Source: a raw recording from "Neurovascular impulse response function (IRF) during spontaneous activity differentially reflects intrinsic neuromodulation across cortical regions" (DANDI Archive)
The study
The authors image the dorsal cortex of awake, head-fixed mice with a wide-field microscope during spontaneous activity, and ask whether the coupling between neuronal activity and blood vessels depends on neuromodulation and arousal, and differs across cortical regions.

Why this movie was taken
It is one of many such recordings, made with a norepinephrine or acetylcholine sensor; this excerpt was not chosen for its content and may be uneventful. Female Thy1-jRGECO1a mouse, no stimulus. Four simultaneous panels show one hemisphere (front up, midline at left), brighter meaning more: neuronal calcium (jRGECO1a, -5.2 to +5.1% dF/F); acetylcholine (GRAB-ACh, -1.4 to +3.0%); total hemoglobin, i.e. blood volume (-2.6 to +3.0 uM); deoxyhemoglobin (-2.8 to +4.0 uM). 188 frames, 0.2 s apart (two 10 Hz frames averaged), 0-37.4 s; spatially smoothed; spatial scale not recorded. Single cells are not resolved. Vessel outlines or dimming in panels 1-2 can be artefacts; motion and bleaching uncorrected. Pupil (run median 0.57): 0.63 at start, about 0.51 by 4 s, 0.57 near 10 s, 0.47 at 18-22 s, then about 0.55. Whisking 0.05-0.16 (run maximum 1.00).

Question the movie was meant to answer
How do calcium, acetylcholine and hemoglobin signals vary over space and time, and are they related to each other or to pupil and whisking?

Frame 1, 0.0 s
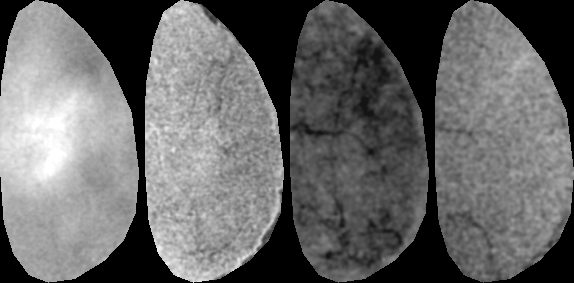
The dorsal cortex is a sheet of excitatory neurons fed by pial arteries, penetrating arterioles and capillaries, and drained by veins. Basal forebrain axons bathe it in acetylcholine. Active neurons normally recruit dilation about a second later, so blood volume rises and oxygenated inflow washes out deoxyhemoglobin. Arousal can change this coupling by altering neuronal firing and by acting on vessel tone, and the recording asks how far that varies between regions without a stimulus.

At the start, Thy1 neurons are co-active in a medial patch midway along the hemisphere, where jRGECO1a is strongest, probably medial sensorimotor cortex including limb and trunk areas. A more lateral posterior area, possibly barrel cortex, is quieter, so activity is regional. GRAB-ACh is moderately above its zero level almost everywhere, with no matching hotspot, as expected of a diffuse signal while the pupil (0.63) is wider than its median.

Blood volume is below its zero level, lowest frontolaterally and along branching surface vessels, and deoxyhemoglobin is near or slightly above its own. The vasculature is thus relatively emptied, perhaps constricted. The active patch has no matching blood-volume rise yet; either the response lags or arousal-related constriction is masking it. One frame cannot separate these.

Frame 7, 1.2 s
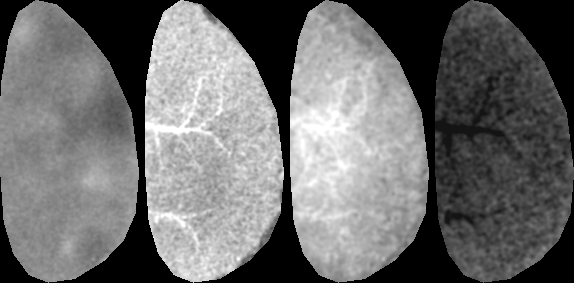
The medial population finishes a burst, and the vessels answer it about 0.6 s later, which favours the lag explanation from the first note. jRGECO1a peaks at 0.2-0.4 s, exceeding the display range, and collapses by 0.8-1.0 s, while smaller lateral and posterior patches activate briefly. Blood volume stays low through the peak, rises from 0.6 s and is greatest over the same medial territory at 0.8-1.0 s, probably because arterioles dilate. It also rises across most of the hemisphere, but neurons were above baseline there too, so broad activity could drive this without a separate arousal signal.

A posterior vessel tree drains sharply at 0.2-0.4 s, as the burst peaks, and has refilled by 1.0-1.2 s. That is fast for ordinary constriction, so movement or compression may contribute.

Deoxyhemoglobin then falls nearly everywhere as inflow outpaces oxygen use. The transverse vessel reaching the midline behaves like a draining vein: its deoxyhemoglobin rises at 0.4-0.6 s, then drops sharply by 1.2 s as oxygenated blood washes through.

GRAB-ACh stays broadly elevated, with a weak medial increase during the burst. Its vessel outlines reverse with deoxyhemoglobin, suggesting residual hemoglobin absorption rather than acetylcholine release.

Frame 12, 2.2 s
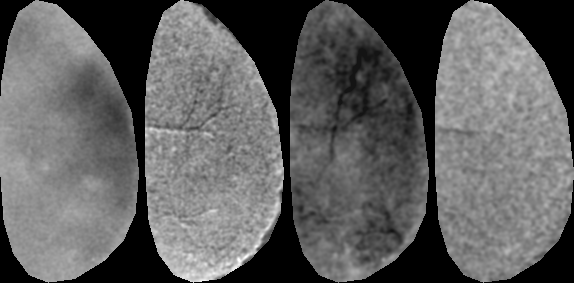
The arterial side now gives back the blood volume it gained. The loss starts at 1.6 s in a frontolateral branching vessel, probably a middle cerebral artery branch, and deepens toward the midline by 2.2 s. The medial territory and a posterior vessel stay fuller longest, as expected if arterioles regain tone first and veins empty later. Deoxyhemoglobin recovers from 1.6-1.8 s and is above zero by 2.2 s as the washout ends; the midline draining vein fades last.

Neurons do not follow one common course. Frontolateral cortex goes quiet from about 1.4 s, spreading medially by 2.0 s, while a posterolateral population fires briefly at 1.8 s. The volume loss spans the hemisphere, but so did the end of the earlier burst: calcium was back at its zero level by 1.2 s, roughly 0.4-0.6 s before blood volume was. Loss of neuronal drive could therefore explain much of it, without requiring a separate vascular signal. Any response to the posterolateral burst is not yet due.

GRAB-ACh peaks near 1.4 s, then falls broadly, perhaps with waning arousal as the pupil narrows, although rising deoxyhemoglobin could dim it too. The paired light-dark vessel edges at 2.2 s suggest movement, not release.

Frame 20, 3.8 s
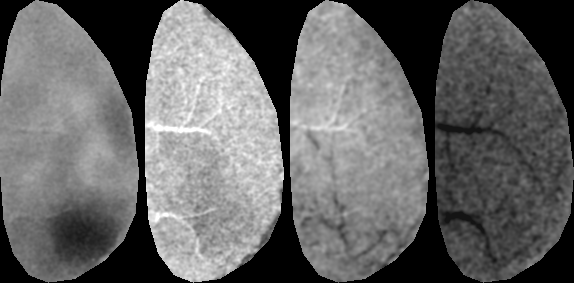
A second wave of neuronal activity crosses the cortex, and a hemisphere-wide rise in blood volume follows. Thy1 neurons activate medially at 2.4 s, engage central and posterolateral patches by 2.8 s, and peak laterally then frontolaterally at 3.0-3.2 s. By 3.8 s a posterolateral population, possibly visual cortex, is strongly silent.

Vessel trees refill in sequence: the frontolateral tree from 2.8 s, while a posterior tree empties most at 2.6-3.0 s and then refills. The frontolateral tree and the lateral limbs of the posterior one have little deoxyhemoglobin counterpart, supporting arterial identity, but the posterior trunk loses deoxyhemoglobin by 3.8 s, so it includes a vein. Posterior emptying about 1 s after the 1.8 s burst argues against simple local coupling there. The hemispheric refill lags the activation by about 0.6-1 s, and because that activation was itself widespread, no separate shared drive is needed.

Midline veins carry deoxygenated blood at 2.8-3.0 s, then oxygenated blood washes them through by 3.8 s.

GRAB-ACh rises as the pupil narrows, so some of its gain may be reduced hemoglobin absorption: its vessels again mirror deoxyhemoglobin. Its weaker central-posterior zone only partly overlaps the silent neurons.

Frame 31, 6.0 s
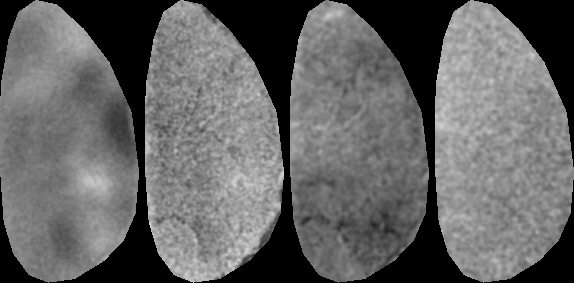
Thy1 neurons pass activity around the lateral cortex, while the blood response spreads more widely than the activity. Activity is broad at 4.0-4.2 s, concentrates laterally at 4.4-4.8 s, moves to frontolateral cortex and a ring around probable barrel cortex by 5.2 s, then contracts to a patch there as the lateral edge falls silent. Posterolateral silence lifts at 4.2 s, returns by 5.2 s and shrinks by 6.0 s.

Blood volume rises across most of the cortex at 4.8-5.0 s, about 0.6-0.8 s after the broad activation. The lateral edge fills with the rest but not beyond it, although its burst was stronger, so the response is poorly focused. Frontolateral volume is falling by 5.6 s and deoxyhemoglobin recovers everywhere by 6.0 s, after activity fades from 5.4 s.

The posterior tree abruptly loses hemoglobin at 4.0 s, stays low to 4.8 s, then partly refills. Its lateral limbs do so without deoxyhemoglobin, as arteries would, but its trunk overlaps a vein losing deoxyhemoglobin; a simultaneous loss in both could also reflect compression or movement.

GRAB-ACh is at its highest so far at 4.0-4.4 s although the pupil is narrow (about 0.51). The peak falls on the deepest deoxyhemoglobin dip, and it declines as deoxyhemoglobin rises, so true acetylcholine change remains uncertain.

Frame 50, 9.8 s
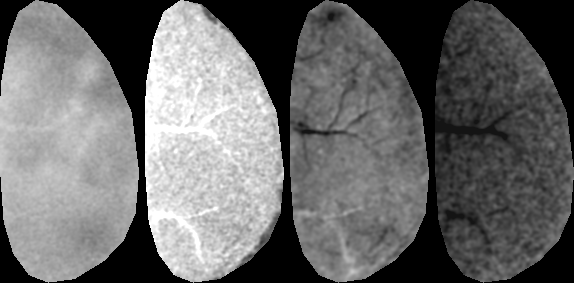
Cortical neurons pass from broad quiet through regional flashes into a shared burst, while blood oxygenation swings from depleted to replenished. jRGECO1a is low over medial and central cortex by 7.2 s, when deoxyhemoglobin peaks and the draining veins stand out, probably because inflow is weak. The quiet is broken at 6.8 s by a brief frontal and posterior flash, and frontomedial blood volume rises by 7.6 s, about 0.8 s later, as local coupling predicts. The lateral edge and probable barrel cortex then fire at 7.6-7.8 s, before deoxyhemoglobin drops steeply at 8.0-8.4 s. Thy1 neurons become widely active from 8.2 s and peak at 8.6 s, too late to have started the reoxygenation, but the earlier flashes could have. The burst probably amplifies it: blood volume rises across the hemisphere to 9.2 s, about 0.6 s later, while activity retreats to a lateral chain. By 9.8 s oxygenated blood floods the midline vein as volume recedes.

The midline tree's sudden volume loss at 8.4 s comes with displaced vessel edges, so it probably includes movement.

GRAB-ACh bottoms near 7.2 s and climbs past its display range at 9.8 s as the pupil widens. Acetylcholine release with arousal is plausible, but vessels still mirror deoxyhemoglobin, so its size is uncertain.

Frontolateral branches now join the midline vein and at least one shares its deoxyhemoglobin loss, so my arterial label for that tree was probably partly wrong.

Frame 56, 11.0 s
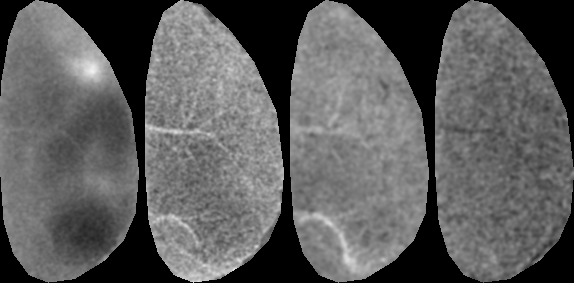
A burst of Thy1 neuronal activity travels through sensorimotor cortex while blood volume responds more diffusely. Frontomedial and lateral populations activate together at 10.0 s and peak at 10.2 s. Activity then runs backward along the lateral edge until 10.6 s, and a frontolateral focus peaks at 10.8 s as posterolateral and then lateral cortex falls silent. Linked cortical areas probably recruit and then suppress one another.

Blood volume rises broadly to 10.8 s, about 0.6 s after the peak, with only a faint lateral preference. Deoxyhemoglobin recovers by 10.4 s as the earlier washout ends, then dips slightly with midline-vein clearing, consistent with a small new inflow. The posterior trunk fills most, beside silent neurons and without a deoxyhemoglobin gain, so local activity does not explain it; arterial filling or movement could.

GRAB-ACh drops within 0.2 s as deoxyhemoglobin rebounds, weakening my reading of its 9.8 s peak as acetylcholine release. Its brief lateral excess at 10.4-10.8 s overlaps the burst, so local release or optical crosstalk is possible.

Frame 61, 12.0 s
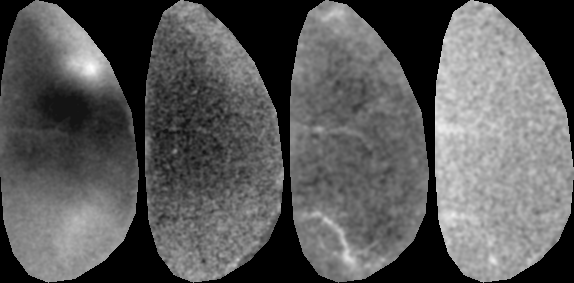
A small frontolateral population of Thy1 neurons fires in repeated pulses while the cortex behind it falls silent. The focus fades at 11.2 s, peaks again at 11.4 s with a strip along the lateral edge, dips at 11.6 s and rebuilds by 12.0 s. This roughly 0.6 s recurrence suggests local re-excitation or a slow network rhythm. Posterolateral neurons recover from silence by 11.8 s, just as medial and central populations shut down, deepest immediately behind the focus; synchronized down-states or inhibition are plausible causes.

Blood volume slips broadly and does not rise at the pulsing focus, while deoxyhemoglobin climbs hemisphere-wide from 11.4 s. That climb precedes the strong central silence, so fading inflow from the earlier response or a shared vascular drive explains it better. The posterior trunk stays full throughout, making brief movement less likely.

GRAB-ACh falls after 11.2 s, most in medial-central cortex. Deoxyhemoglobin is more uniform, so absorption alone fits poorly; reduced acetylcholine or calcium crosstalk could contribute.

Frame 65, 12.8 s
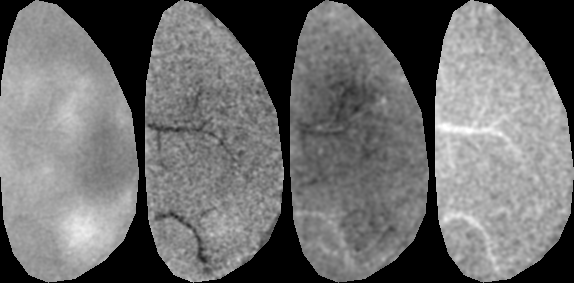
Cortical neurons leave their shared silence by 12.6 s. The frontolateral pulse stops by 12.2 s; at 12.4 s an active lateral strip separates shrinking frontocentral silence from a new quiet patch in probable barrel cortex. jRGECO1a then recovers broadly within 0.2 s, probably a synchronized down-to-up transition, and posterolateral and central populations lead at 12.8 s while lateral cortex lags.

Midline and posterior trunks gain deoxyhemoglobin at 12.2-12.4 s, as expected of veins when inflow is weak, making the posterior trunk probably venous. At 12.6 s, together with the neuronal jump, the whole hemisphere loses about 0.9 uM of blood volume and 1 uM of deoxyhemoglobin, most along the midline tree and its branches, and largely regains both by 12.8 s. That is too fast for ordinary dilation; movement as the cortex switches state, or brief venous compression, is likelier. Residual frontocentral volume loss overlaps the earlier silence, so delayed local coupling may contribute.

GRAB-ACh's medial-central deficit lifts with calcium and outlasts the transient, so release or calcium crosstalk remains possible.

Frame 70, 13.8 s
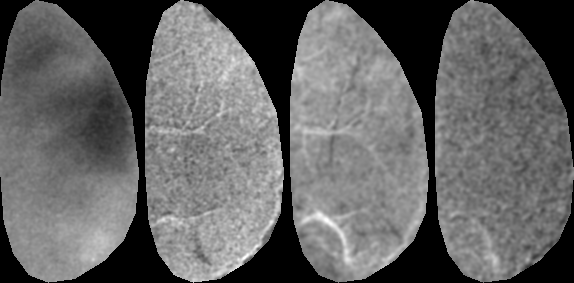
Oxygenated blood refills the cortex as Thy1 neurons run through another lateral burst and into silence. Posterolateral activity gives way at 13.2 s to a lateral and frontolateral ring around still-quiet probable barrel cortex. The lateral edge holds out at 13.4 s, and by 13.8 s that lateral territory is deeply silent, as in earlier burst-then-suppression cycles.

Blood volume rises hemisphere-wide from 13.2 s, about 0.6 s after the broad neuronal recovery at 12.6 s. It is too early and widespread to answer the lateral burst, but the recovery was equally widespread, so ordinary delayed coupling to it is enough. Deoxyhemoglobin falls steeply at 13.2-13.6 s and the midline vein clears. The posterior trunk swells as its deoxyhemoglobin partly washes out, supporting a venous identity.

GRAB-ACh dips at 13.0 s without a matching deoxyhemoglobin rise, then recovers by 13.8 s, even over silent lateral neurons. That weakens calcium crosstalk; acetylcholine change is plausible, although washout and movement at 13.4 s contaminate it.

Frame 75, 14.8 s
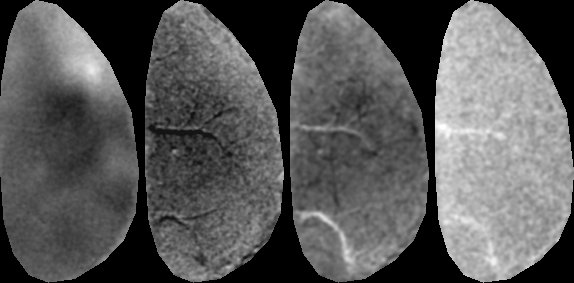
Arteries shrink back and oxygen delivery wanes while Thy1 neurons repeat their lateral cycle. Lateral silence widens at 14.0 s; at 14.2 s frontocentral and lateral-posterior populations fire on either side of it. Activity then contracts to the frontolateral focus, which peaks at 14.6 s as the cortex behind it shuts down. This repeats the 12.0 s arrangement, suggesting a preferred network sequence.

Blood volume falls hemisphere-wide by 14.2 s, most along a branching tree already low at 13.8 s and without a matching deoxyhemoglobin change, probably arteries leading the loss. The frontocentral burst brings no local refill by 14.8 s, when a response would be due. Deoxyhemoglobin climbs from 14.2 s; midline and posterior trunks stay full and gain it by 14.6-14.8 s, as expected of veins under weak inflow.

GRAB-ACh dims medially and centrally by 14.0 s, before the clear deoxyhemoglobin rise, so acetylcholine may truly fall. Later dimming and dark veins at 14.8 s include absorption.

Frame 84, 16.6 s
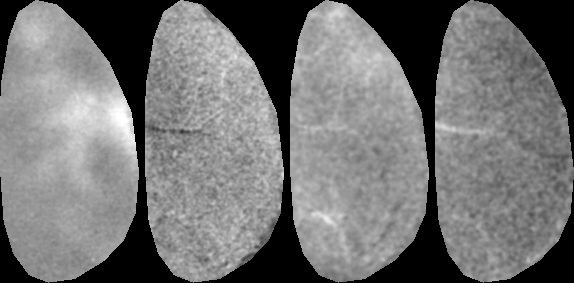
Oxygenated blood begins to replenish the cortex as neurons leave another frontolateral pulse-and-silence cycle. The focus is silent at 15.0-15.2 s and fires again at 15.4 s, about 0.8 s after its 14.6 s peak, then collapses by 15.6 s with silence just behind it. The recurrence persists, but it is slower than near 12 s, so any preferred rhythm is loose. Outside the focus, Thy1 neurons recover gradually from 15.2 s and broadly by 16.0 s; a lateral edge population bursts at 16.4 s and recruits central cortex at 16.6 s around still-quiet probable barrel cortex.

Deoxyhemoglobin peaks near 15.4-15.6 s, with veins prominent, and is falling from 15.8 s, while frontocentral arteries still look emptied; blood volume refills broadly by 16.2-16.6 s. The turn in deoxyhemoglobin comes about 0.6 s after neurons begin to recover, and the refill shortly after the broad recovery, so delayed coupling to neurons explains both without a vascular lead. The midline vein's abrupt volume loss at 16.0 s may include movement.

GRAB-ACh stays medially low at 16.4 s despite washout, then jumps widely by 16.6 s, more than deoxyhemoglobin changes. Acetylcholine release is plausible, though movement or crosstalk remains possible.

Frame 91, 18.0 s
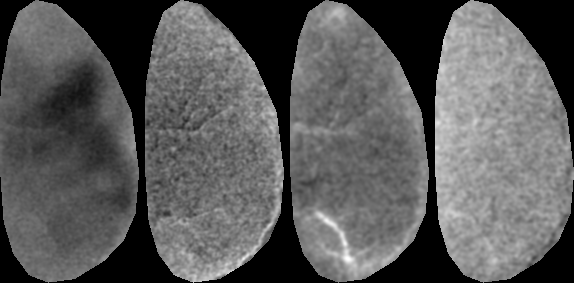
Thy1 neurons run another lateral cycle, but it ends in deep frontocentral silence without the usual persistent frontolateral focus, so that sequence is preferred rather than fixed. Activity enters probable barrel cortex by 17.0 s as posterolateral neurons fall silent. The lateral edge fires again at 17.6 s; by 17.8 s frontomedial neurons join and posterolateral cortex recovers. Frontocentral cortex then shuts down within 0.2 s, probably in a synchronized down-state.

Blood volume is high to 17.2 s, plausibly including a delayed response to the 16.4-16.6 s activity, then falls broadly by 17.6 s. Deoxyhemoglobin bottoms near 17.0-17.2 s as the midline vein clears, then rebounds. Both reversals precede the deep silence, so it cannot have caused them. The posterior trunk stays swollen throughout, consistent with slow venous emptying.

GRAB-ACh falls medially at 16.8-17.0 s while deoxyhemoglobin is still low, then rebounds at 17.2 s as calcium drops. Neither deoxyhemoglobin nor simple calcium crosstalk explains this well. Its later medial decline accompanies pupil narrowing, but rising deoxyhemoglobin contaminates it.

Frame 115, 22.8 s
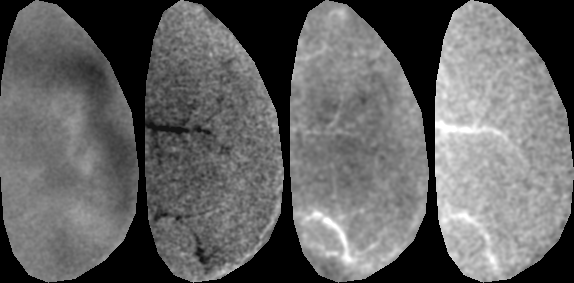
Cortical neurons and blood vessels complete another strong cycle while the pupil is near its narrowest, so it does not require wide-pupil arousal, although whisking is modestly raised as it starts (0.12 on average at 18.0-19.5 s). After the 18.0 s silence, Thy1 neurons are broadly active medially and posteriorly by 18.8 s, beside silent lateral cortex, and activity reaches the lateral edge by 19.2-19.6 s. By 19.6 s probable barrel cortex is active and posterolateral neurons are silent; by 20.4 s central and lateral populations are deeply suppressed except for two small islands. A frontal flash at 20.6 s collapses within 0.2 s into even deeper frontocentral silence, and recovery is patchy thereafter.

Blood volume peaks at 19.6 s and deoxyhemoglobin bottoms at about 20.0 s, in the order expected after the 18.8-19.4 s activity. Volume falls by 20.4 s as neurons quieten, and deoxyhemoglobin then accumulates in veins by 22.0-22.8 s as inflow weakens; a frontocentral branch is already refilling at 22.8 s. A longitudinal vessel crossing the midline tree stays emptied at 18.8-19.8 s without a deoxyhemoglobin counterpart, probably a constricted artery.

GRAB-ACh rises at 19.6 s, then dims centrally at 20.4 s despite low deoxyhemoglobin. Falling acetylcholine is plausible, but both changes parallel calcium, so crosstalk remains possible. Later dimming and dark veins include absorption.

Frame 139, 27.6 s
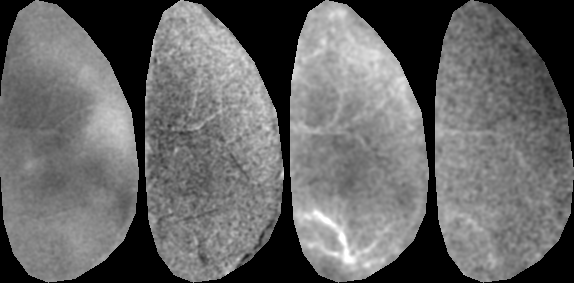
Neurons and vessels come closer to local coupling here than in most earlier cycles, although a broad response still contributes. The lateral edge bursts strongly at 23.4 s, and lateral blood volume stands slightly above the rest at 24.0-24.2 s. Thy1 activity otherwise shrinks to a frontocentral island by 23.6 s, and by 24.4 s frontal and lateral cortex is deeply silent, probably in a synchronized down-state. Blood volume dips at 24.6 s and deoxyhemoglobin rebounds by 24.8 s, consistent with a delayed response to that silence.

The lateral edge fires again at 25.6-25.8 s, and its blood volume is about 0.45 uM above the hemispheric mean by 26.4 s. Frontolateral neurons then pulse at 26.8 and 27.2 s beside silent lateral cortex, which is itself active by 27.6 s. Frontal blood volume rises by 27.0 s and deoxyhemoglobin is lowest frontolaterally at 27.6 s, as local dilation predicts. Deoxyhemoglobin had been falling since 25.0 s, after neurons left the silence, so the frontolateral pulses deepened the reoxygenation rather than started it. The posterior trunk stays full as its deoxyhemoglobin washes out, again fitting a vein.

GRAB-ACh stays low through 25.2 s, but deoxyhemoglobin is raised throughout, so absorption contributes and a real acetylcholine trough is unproven. Its later frontolateral rise matches falling deoxyhemoglobin and possible movement, so release remains uncertain.

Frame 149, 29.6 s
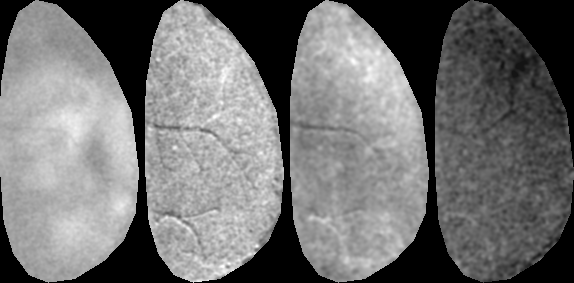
Cortical neurons end another frontolateral pulse-and-silence cycle with an abrupt, near-hemispheric return of activity. Thy1 activity leaves lateral cortex by 28.0 s, while the frontolateral focus fires at 27.8 s and more weakly at 28.2 s, with deep silence behind it. By 29.0 s most cortex is active, strongest posteromedially, probably a down-to-up transition. At 29.6 s central and lateral-edge populations surround quiet probable barrel cortex.

The vessels reproduce this pattern: medial and central blood volume drains by 28.8 s, about 0.6-0.8 s after the silence there, while frontolateral volume stays high. By 29.6 s deoxyhemoglobin falls widely, deepest frontolaterally, suggesting local dilation after the focus, with added inflow about 0.6 s after the broad activation. The midline tree loses hemoglobin abruptly at 29.0 s, together with the neuronal jump, and partly regains it by 29.2 s. Delayed coupling can explain the broad central loss, but movement or brief venous compression better fits this sharp vessel change. The posterior trunk is emptier by 29.6 s.

GRAB-ACh jumps widely at 29.0 s, before the main washout, so release is plausible, though calcium crosstalk and movement remain possible. Paired edges and a darkened midline vessel at 29.2-29.6 s suggest displacement, so that vessel's dimming says little about release.

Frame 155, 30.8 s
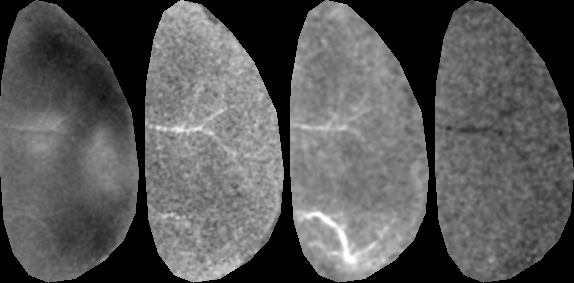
Thy1 neurons run another lateral burst, which invades probable barrel cortex before frontal cortex shuts down. The lateral edge fires hardest at 29.8-30.0 s. Activity then moves inward to fill barrel cortex by 30.4 s, while a frontocentral strip lights and fades. By 30.8 s frontal, frontolateral and posterolateral neurons are deeply silent, leaving barrel and medial islands. No frontolateral focus persists, as at 18.0 s.

Deoxyhemoglobin stays low over the whole hemisphere at 29.8-30.6 s, and the midline vein clears, as expected after the broad return of activity at 29.0 s; it begins to recover by 30.8 s. Frontolateral blood volume falls from 29.8 s, and the lateral burst brings no matching local rise by 30.8 s, so local coupling loosens again. The posterior trunk fills strongly by 30.2 s with almost no deoxyhemoglobin gain, implying mainly oxygenated blood, which a vein could carry during this washout.

GRAB-ACh stays broadly high to 30.6 s, then dims medially and frontally with both neuronal silence and rising deoxyhemoglobin, so falling acetylcholine is unproven. Its midline vessel is bright through 30.0-30.8 s while deoxyhemoglobin there is low, the usual mirror image left by incomplete hemoglobin correction.

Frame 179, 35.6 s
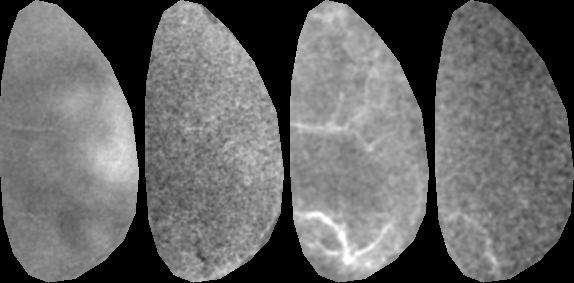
Thy1 neurons repeat the lateral cycle while an arteriole-like vessel constricts and reopens. Activity returns abruptly across the hemisphere at 31.2 s, surrounds quiet barrel cortex at 31.6 s, then narrows to the frontolateral focus, which peaks at 32.6 s beside deep lateral silence. Central and then lateral-edge neurons fire at 32.8-33.2 s, the focus pulses once more at 34.6 s, and frontal and lateral cortex is quiet by 34.8 s. Activity returns broadly at 35.0-35.2 s, ending in the lateral edge and probable barrel cortex at 35.4-35.6 s.

A longitudinal vessel crossing the midline tree, faintly full at 31.6-32.4 s, loses blood volume at 33.4-34.8 s without a deoxyhemoglobin counterpart, probably arterial constriction. Frontolateral and lateral blood volume rises at 33.4-33.8 s meanwhile, about 0.6 s after the 32.8-33.2 s bursts, as local coupling predicts. Central refill and frontolateral deoxyhemoglobin loss by 35.6 s follow the broad 35.0 s activation by a similar delay. The full posterior trunk gains deoxyhemoglobin from 33.2 s, making it probably venous after all.

The sudden midline-tree volume loss at 35.0 s coincides with the neuronal jump and displaced vessel edges, so movement probably contributes.

GRAB-ACh dims by 32.4 s before deoxyhemoglobin rises, and medially stays low at 33.2-34.0 s, so an acetylcholine decline is plausible, but absorption deepens it; vessel edges at 34.8 s indicate movement.

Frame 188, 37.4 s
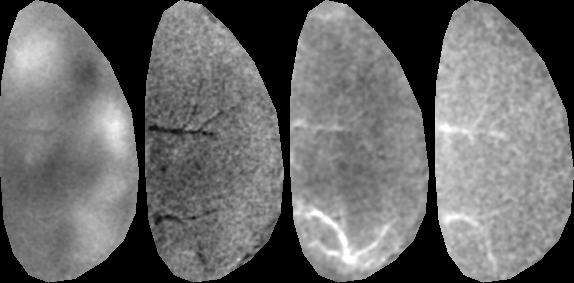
Thy1 neurons end the lateral burst in another deep down-state, then restart in two separate places as blood oxygenation wanes. Probable barrel cortex stays active at 36.0-36.2 s while the surrounding cortex quietens. By 36.4 s frontolateral and lateral silence passes below the display range. Medial neurons recover by 36.8 s, then a frontomedial population and the lateral edge fire together at 37.0-37.4 s, sparing the usual frontolateral focus.

Blood volume shows no clear local rise after the barrel burst. It falls broadly from 36.4 s as deoxyhemoglobin climbs, about 0.4-0.6 s after most cortex began to quieten at 35.8-36.0 s, so delayed loss of neuronal drive fits; the deepest silence came too late to be its cause. The midline and posterior trunks gain deoxyhemoglobin by 37.4 s, as veins would. Any response to the final burst falls after the recording.

GRAB-ACh dips with calcium at 36.4 s, but falls again by 37.2 s while calcium rises, so simple crosstalk cannot explain the second drop. Dark veins show absorption contributes; the stronger medial dimming leaves acetylcholine decline plausible.

